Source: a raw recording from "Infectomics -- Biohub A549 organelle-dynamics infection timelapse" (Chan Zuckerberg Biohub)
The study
Live A549 human lung adenocarcinoma cells carrying a fluorescent organelle reporter are filmed in 3D on Mantis, a combined label-free and light-sheet microscope, without virus or after infection. With this marker the archive has 8 uninfected fields (wells B1, B3) and 8 dengue fields (MOI 5; wells B2, C2).

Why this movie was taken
It is one uninfected control field, well B1, with no virus or vehicle added. It was not chosen for any event. Top panel: fluorescence, green = TOMM20 (mitochondria). A viral sensor (magenta) is listed, but this well shows only background there, so its cells appear to lack it. Bottom panel: label-free phase of the same field, one plane. 125 frames, 10 min apart, from 4 h to 24.67 h after the other wells were infected (taking the archive's time as the first frame). 0.185 µm per pixel. Fluorescence is a projection that may not span the whole cell depth, shown with gamma 0.7 and fixed contrast; the brightest parts can saturate. Bleaching, drift and focus are uncorrected. Fields of one well can overlap, so they are not independent replicates.

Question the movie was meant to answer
Without virus, how do the mitochondrial signal and the cells' shape, position and number behave over about 20 h, as a baseline for the dengue wells?

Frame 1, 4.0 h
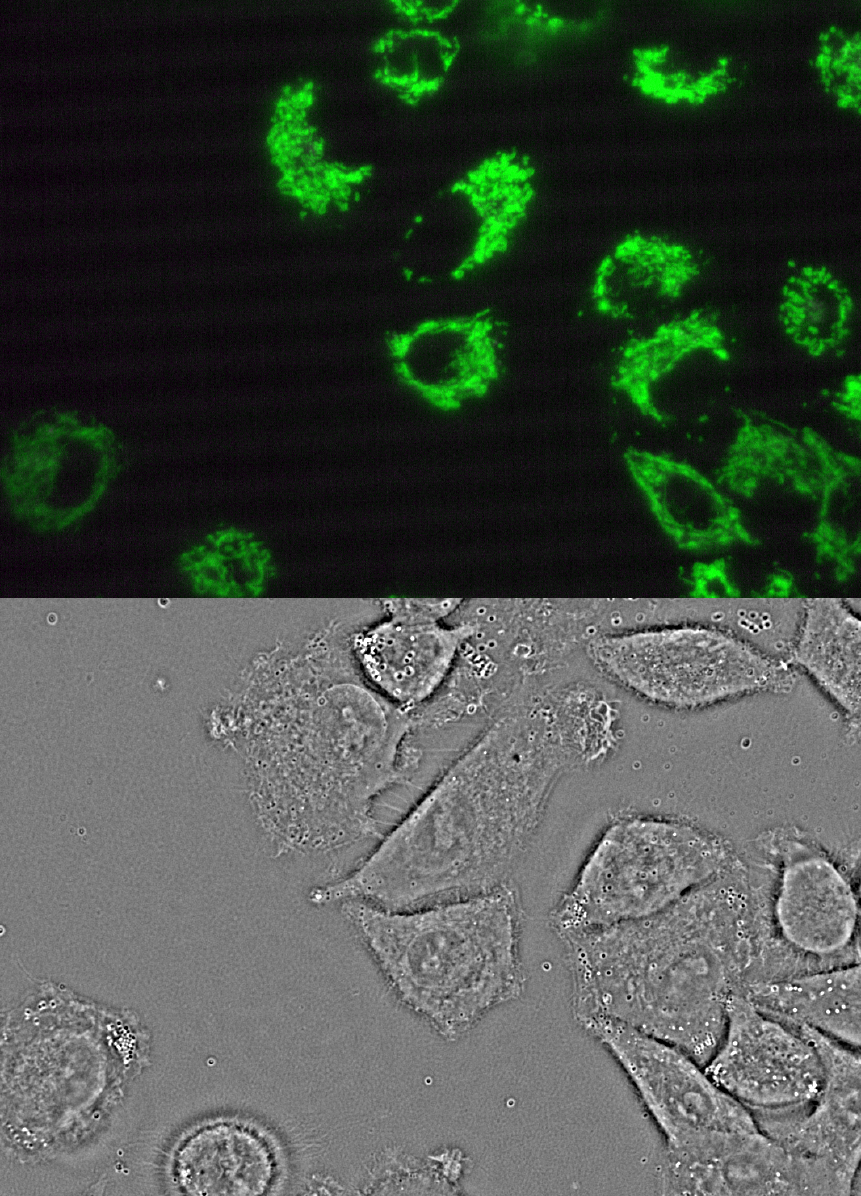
These are A549 cells, an alveolar-type lung carcinoma line, crawling and dividing on the substrate without virus. TOMM20 is a receptor of the outer-membrane complex that imports nuclear-encoded proteins into mitochondria, so its signal reports where mitochondria are and roughly how much tagged protein they carry, not their membrane potential. Mitochondria normally move on microtubules and are reshaped by fusion and fission. Dengue is known from other work to alter this balance, so the baseline must show how much networks, brightness, shape and cell number change without infection.

The culture is sparse, with open substrate beside loose groups. Most cells are spread and in interphase, with nuclei and nucleoli visible in phase. Their mitochondria pack around the nucleus as rings or one-sided crescents of short rods and threads, leaving thin peripheral cytoplasm nearly empty. The elongated central cell looks polarised: it has a ruffled end and a narrow opposite tail, and its mitochondria lie on the ruffled side of the nucleus, so it is probably migrating that way. A round cell near the lower edge is ringed by fine fibres, probably retraction fibres left as it rounded for mitosis, though no chromosomes are resolved. TOMM20 brightness differs between cells, which may reflect reporter expression or depth.

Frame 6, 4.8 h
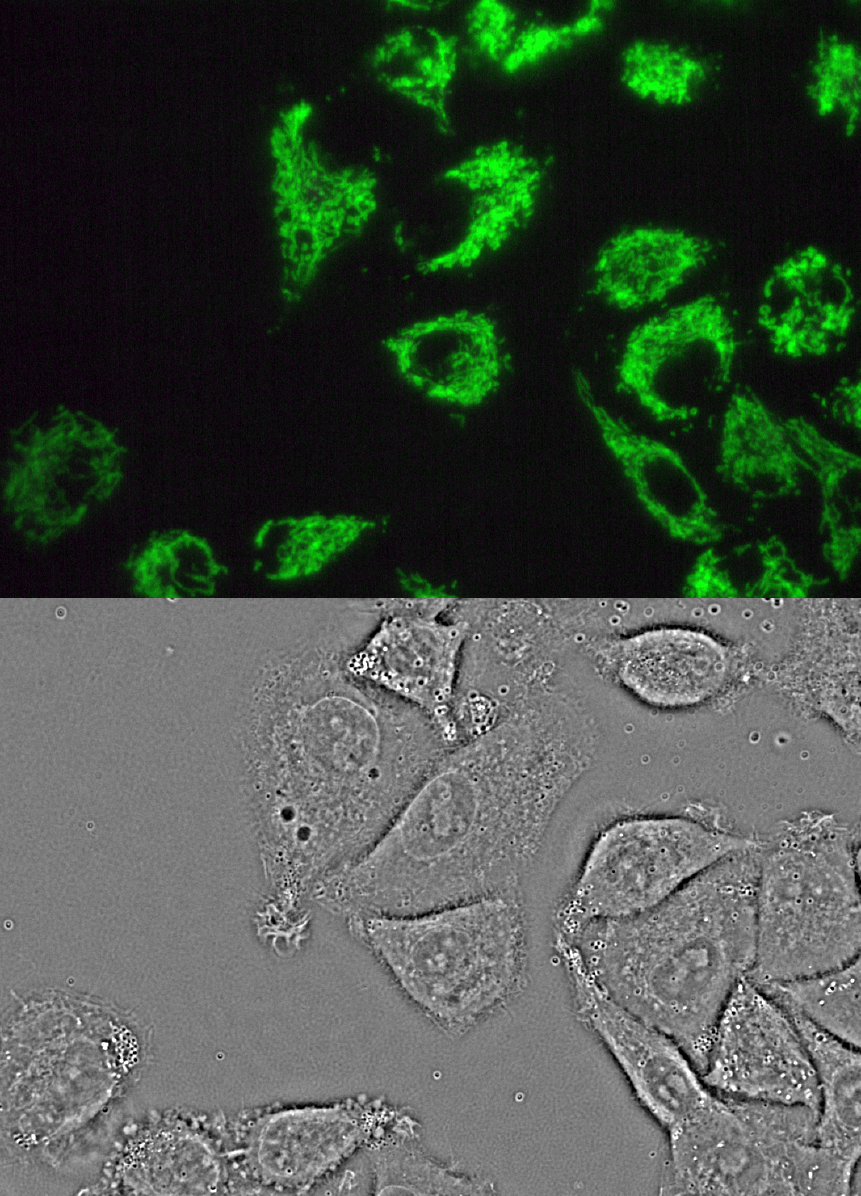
The round cell was indeed in mitosis: by 4.2 h it has cleaved in two, and by 4.8 h both daughters are re-spreading, still joined by a thin link, probably the midbody bridge before abscission. Both inherited mitochondria, which go from short, scattered pieces at cleavage to longer threads, fitting the fusion known to rebuild networks after mitosis. One daughter spreads faster, ruffling at the end away from its sister.

The large upper-left cell shifts its ruffling from its outer side to its lower end, and its mitochondria extend that way from a crescent into a triangle, probably along microtubules. Dark vacuoles appear inside it, possibly macropinosomes from the ruffles. A spindle-shaped cell at the lower right sends a process along its neighbours, with mitochondria threading into it. A compact cell nearby flattens while the upper-right spindle cell shortens.

The central cell loses its ruffle and barely advances, so my migration reading is weakened.

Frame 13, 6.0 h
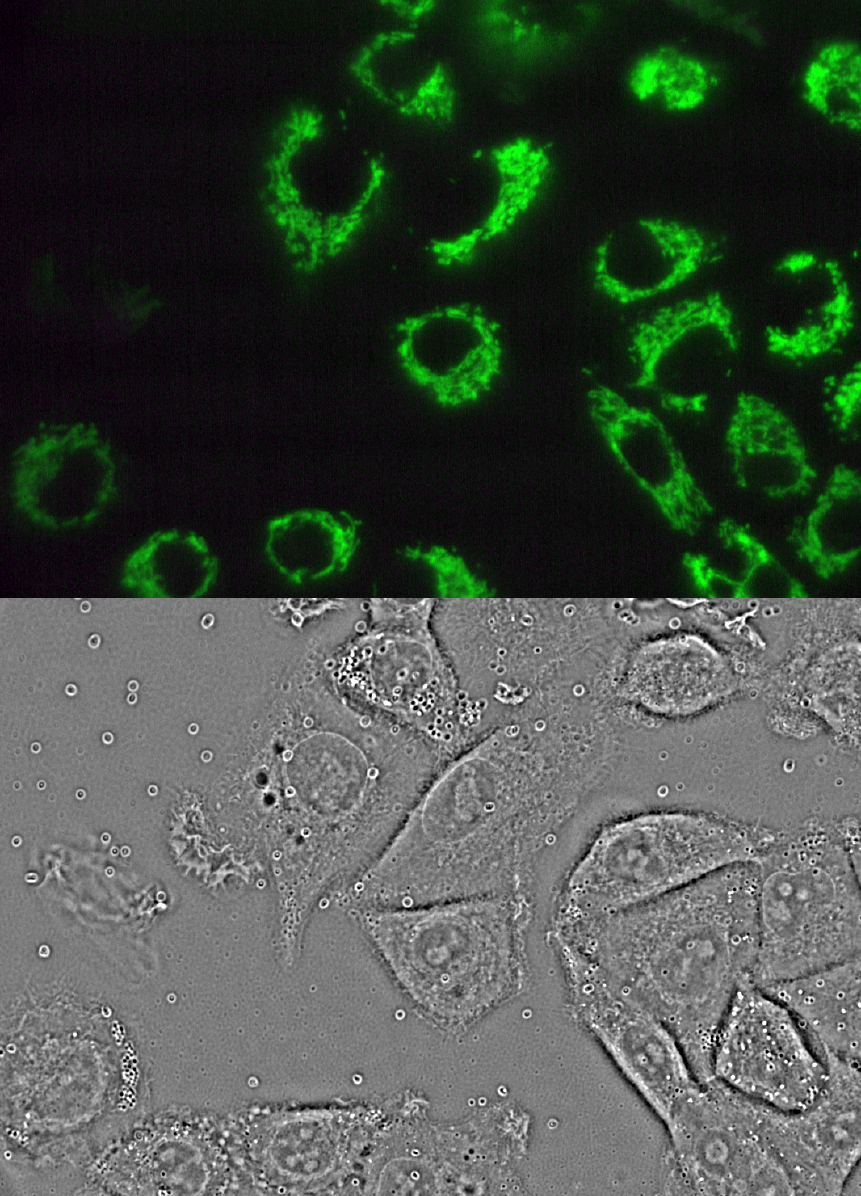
The upper-left cell reverses its polarity. The ruffle at its lower end dies by 5.3 h and that end thins into a tail, while a new ruffle forms on its outer side from 5.2 h and spreads onto open substrate by 6.0 h. Its mitochondria follow later, pulling back from the tail after 5.3 h into a perinuclear crescent. This probably reflects actin growth moving between competing edges, with no lasting front. The central cell ruffles again at its upper end around 5.3 h, then stops, and stays in place.

The two daughters are flatter, and nucleoli are clear in the faster one, fitting completed nuclear rebuilding. A phase-dense rod with a swelling, probably the midbody in its bridge, still joins them at 5.7 h and is gone at 6.0 h, so abscission is likely about 1.5 to 1.8 h after cleavage. A neighbour spreads into view beside them, ruffling at its free edge.

Mitochondrial rings become cleaner in most cells together, more likely a higher focal plane than network remodelling. Faint wisps from 5.7 h match drifting crumpled bodies in phase and show in both fluorescence channels, so they are probably autofluorescent cell remnants rather than TOMM20-bearing mitochondria. No new division is visible.

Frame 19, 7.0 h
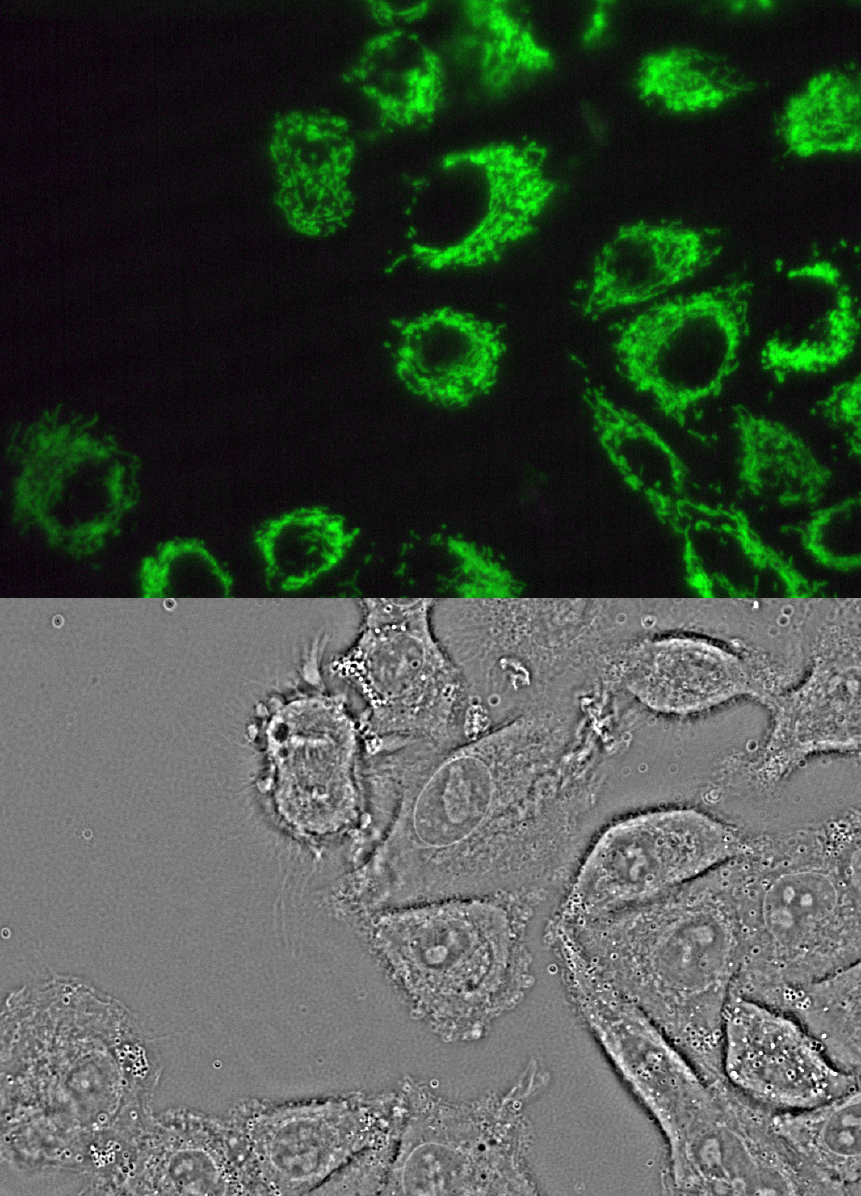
The upper-left cell enters mitosis. At 6.5 h it is still spread with mitochondria ringing the nucleus, but nucleoli can no longer be told apart inside an intact nuclear outline, which fits prophase. By 6.7 h it has rounded and lost that outline, leaving retraction fibres anchored to the substrate, and its large dark vacuoles stay inside. By 6.8 h short mitochondrial pieces fill it, fitting loss of the nuclear barrier and mitotic fission. At 7.0 h it has elongated, is slightly waisted and blebs at its edges. A sharp transverse bar in its upper half faces a shorter, fainter one in the lower half; these are probably the two separating chromosome sets, which suggests anaphase. Blebs are known to relieve cortical pressure at this stage.

The neighbouring central cell keeps its position while its mitochondria spread around the nucleus. In the right-hand group, rings fill in and longer peripheral threads appear together, probably because focus has moved closer to the substrate, so this is weak evidence for fusion.

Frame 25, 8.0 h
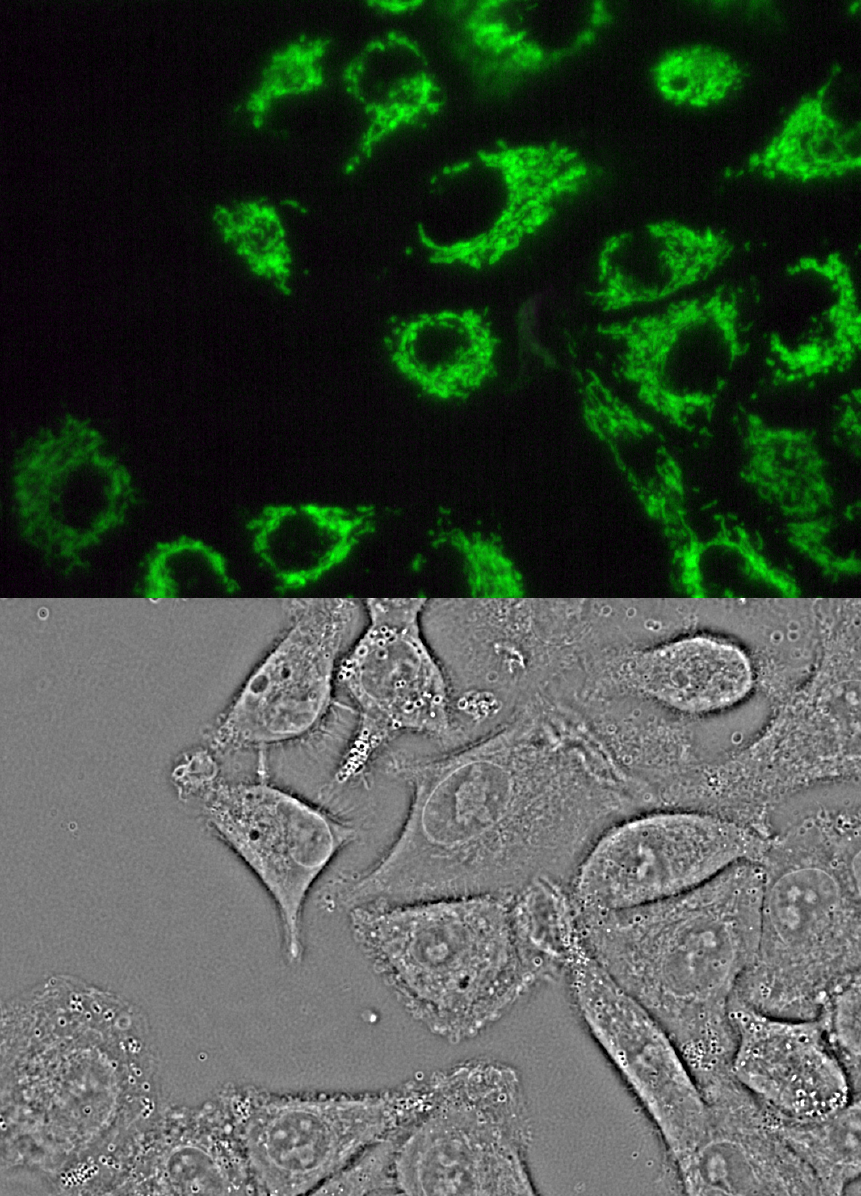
The upper-left cell completes cleavage, which supports the anaphase reading: by 7.2 h it is two cells, about half an hour after rounding. The daughters start to re-spread, but a bridge with a central swelling, probably the midbody, still joins them at 8.0 h, so abscission is unfinished. Each inherits mitochondria, gathered to one side, and at least one of the parent's dark vacuoles. In the lower daughter a nuclear outline has reappeared beside the cluster. It blebs or ruffles at its outer edge and draws out a tail from about 7.7 h, possibly along old retraction fibres.

The vesicle-rich neighbour grows a process past them from about 7.3 h. Mitochondria clearly enter it only by 8.0 h, again trailing the edge. The elongated central cell keeps its nucleus in place. Some mitochondria reach toward its upper end, but much of the folded material there is a drifting cell remnant that lodged against it by 6.7 h and carries faint, thread-free fluorescence, so this is poor evidence of a leading ruffle.

The upper-right spindle cell shortens and rounds from 7.3 h. This could be premitotic or simple retraction; no chromosomes are resolved. A cell at the right margin draws back out of view between 7.7 and 8.0 h, for an unknown reason.

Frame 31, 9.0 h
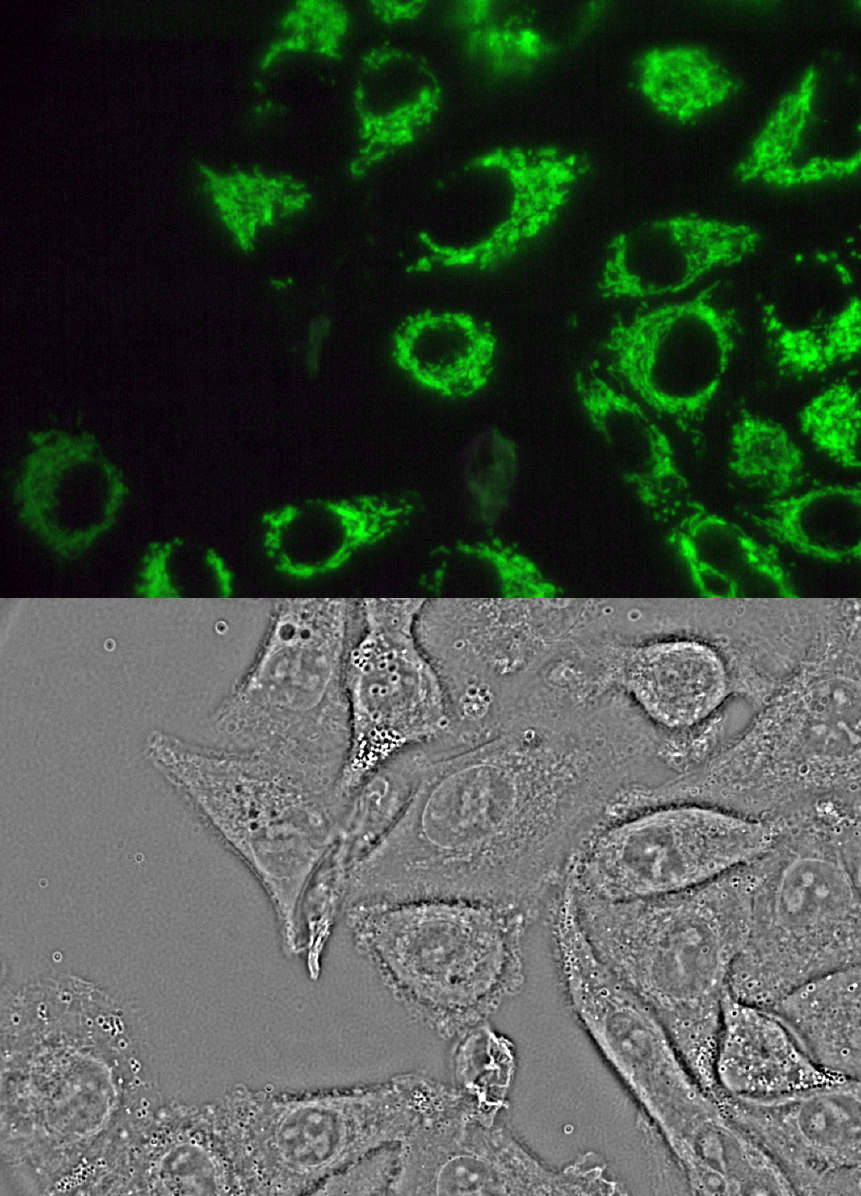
The daughters of the upper-left division complete abscission and move from rounding recovery to spreading. Their bridge is intact at 8.0 h; by 8.2 h its arms are gone and only a small dense body lies between them, probably the midbody remnant, so the link lasted about an hour after cleavage. The lower daughter stops blebbing by about 8.3 h and flattens into a broad triangle, its mitochondria staying on the outer side of the nucleus. The upper one extends a thin sheet back toward its sister, still nearly empty of mitochondria.

The folded material over the elongated central cell's end clears by about 8.7 h while its nucleus and mitochondrial crescent stay put, so it is not migrating.

The upper-right spindle cell rounds further, and mitochondria now cover its nuclear region. This favours mitotic entry slightly, but thickening or an out-of-focus nucleus could look the same. The cell that left the right margin returns by 8.2 h with a smooth, rounded edge, then flattens, its mitochondria packed as a dense ring; mitosis just outside the field is possible but unseen.

A crumpled body beside the central compact cell drifts off by 8.3 h and settles near the lower cells; another appears at 9.0 h. Their faint signal, diffuse and lacking mitochondrial threads, suggests autofluorescent dead-cell remnants.

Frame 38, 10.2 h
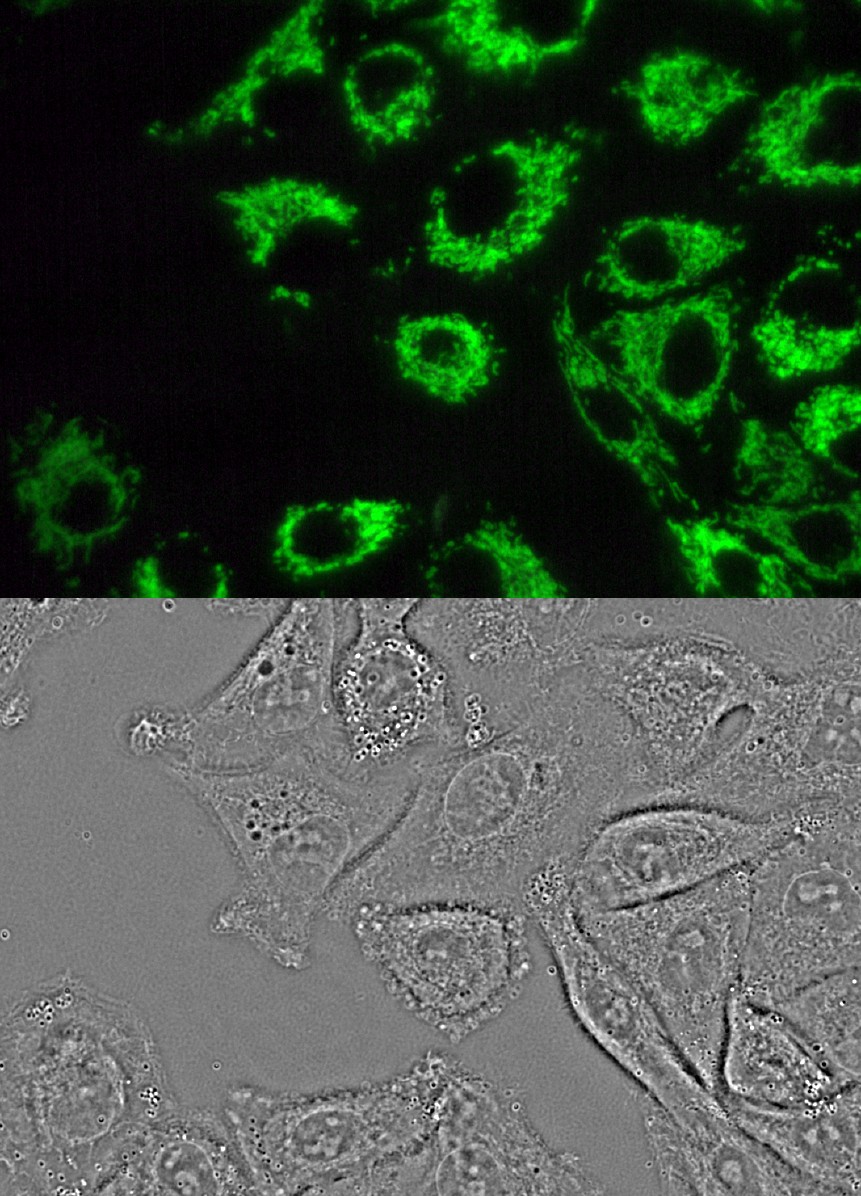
The upper-right spindle cell re-spreads without dividing: its rounded body turns angular by 9.2 h and is flat by 10.2 h, so my lean toward mitotic entry was wrong and this was probably a transient contraction or loss of adhesion.

Both daughters of the upper-left division now build active edges of their own. The upper one ruffles at its outer corner from about 9.3 h, and its mitochondria stretch toward it by 10.0 to 10.2 h. The lower one keeps a thin tail until 9.8 h, then turns that tail into a ruffled lamella, with only a few mitochondria on that side of the nucleus. Protrusion again leads and organelles follow. The vesicle-rich neighbour withdraws its process, and its vesicles gather around the nucleus.

In the right-hand group, the elongated cell's end bordering open substrate becomes ruffled as threads advance into it, probably along microtubules. Mitochondria sharpen across many cells by 10.2 h, so focus may exaggerate thread length. No new division is visible.

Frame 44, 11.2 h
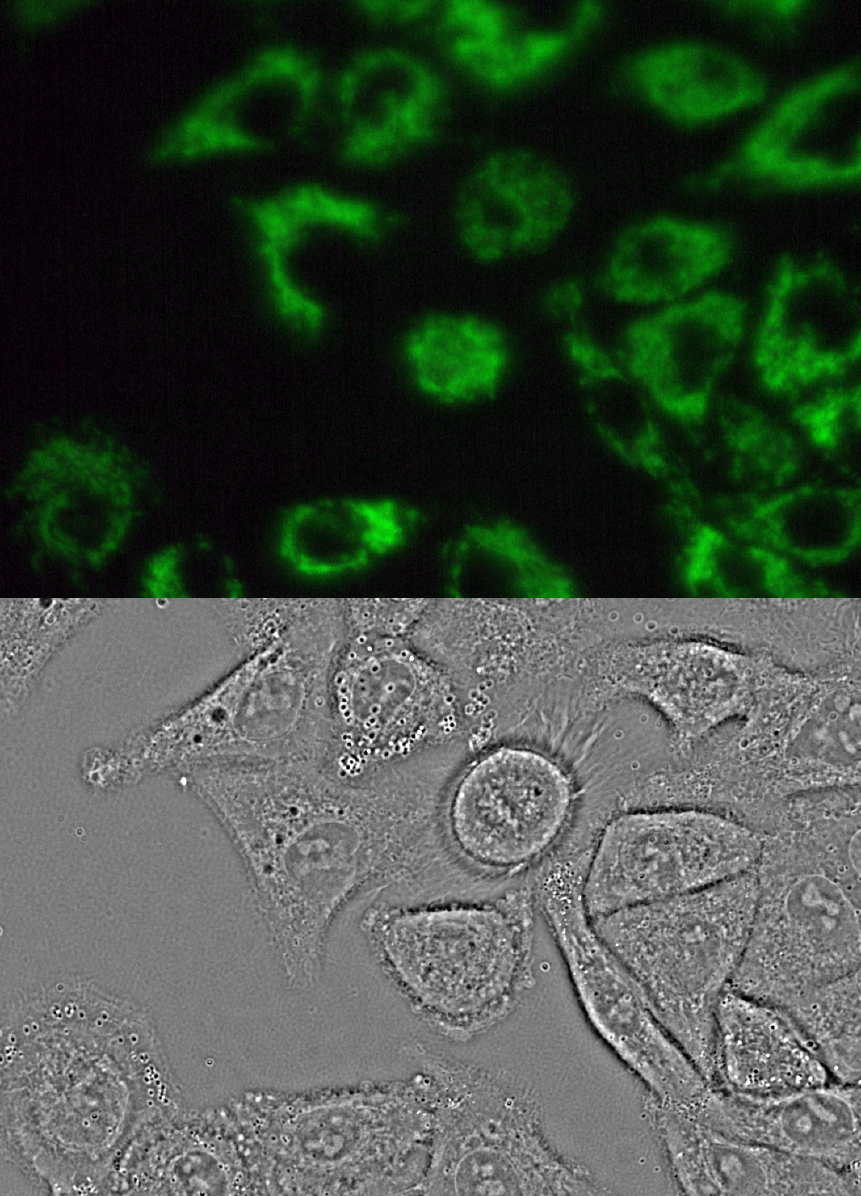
The large central cell enters mitosis, so its long stay in place ended in division preparation rather than migration. It is flat with a clear nucleus at 10.5 h, pulls in its margins by 10.8 h as nuclear detail fades, and is round by 11.0 h, leaving retraction fibres that keep it anchored. Its mitochondrial crescent breaks into scattered dots by 11.0 h while neighbours in the same focus keep threads, so this is better evidence for mitotic fission than before; in other cells CDK1 drives it through DRP1. At 11.2 h an oblique bar crosses the mitochondria-poor interior in phase, probably chromosomes aligned on a metaphase plate. Cleavage has not begun.

In the earlier division's daughters, the upper one lengthens behind its outer ruffle. The lower one's ruffled lamella narrows to a thin tip from 10.3 h, yet mitochondria keep advancing along that side, so organelle position again lags the edge.

At 11.2 h mitochondria blur in every cell: defocus, not fragmentation or loss.

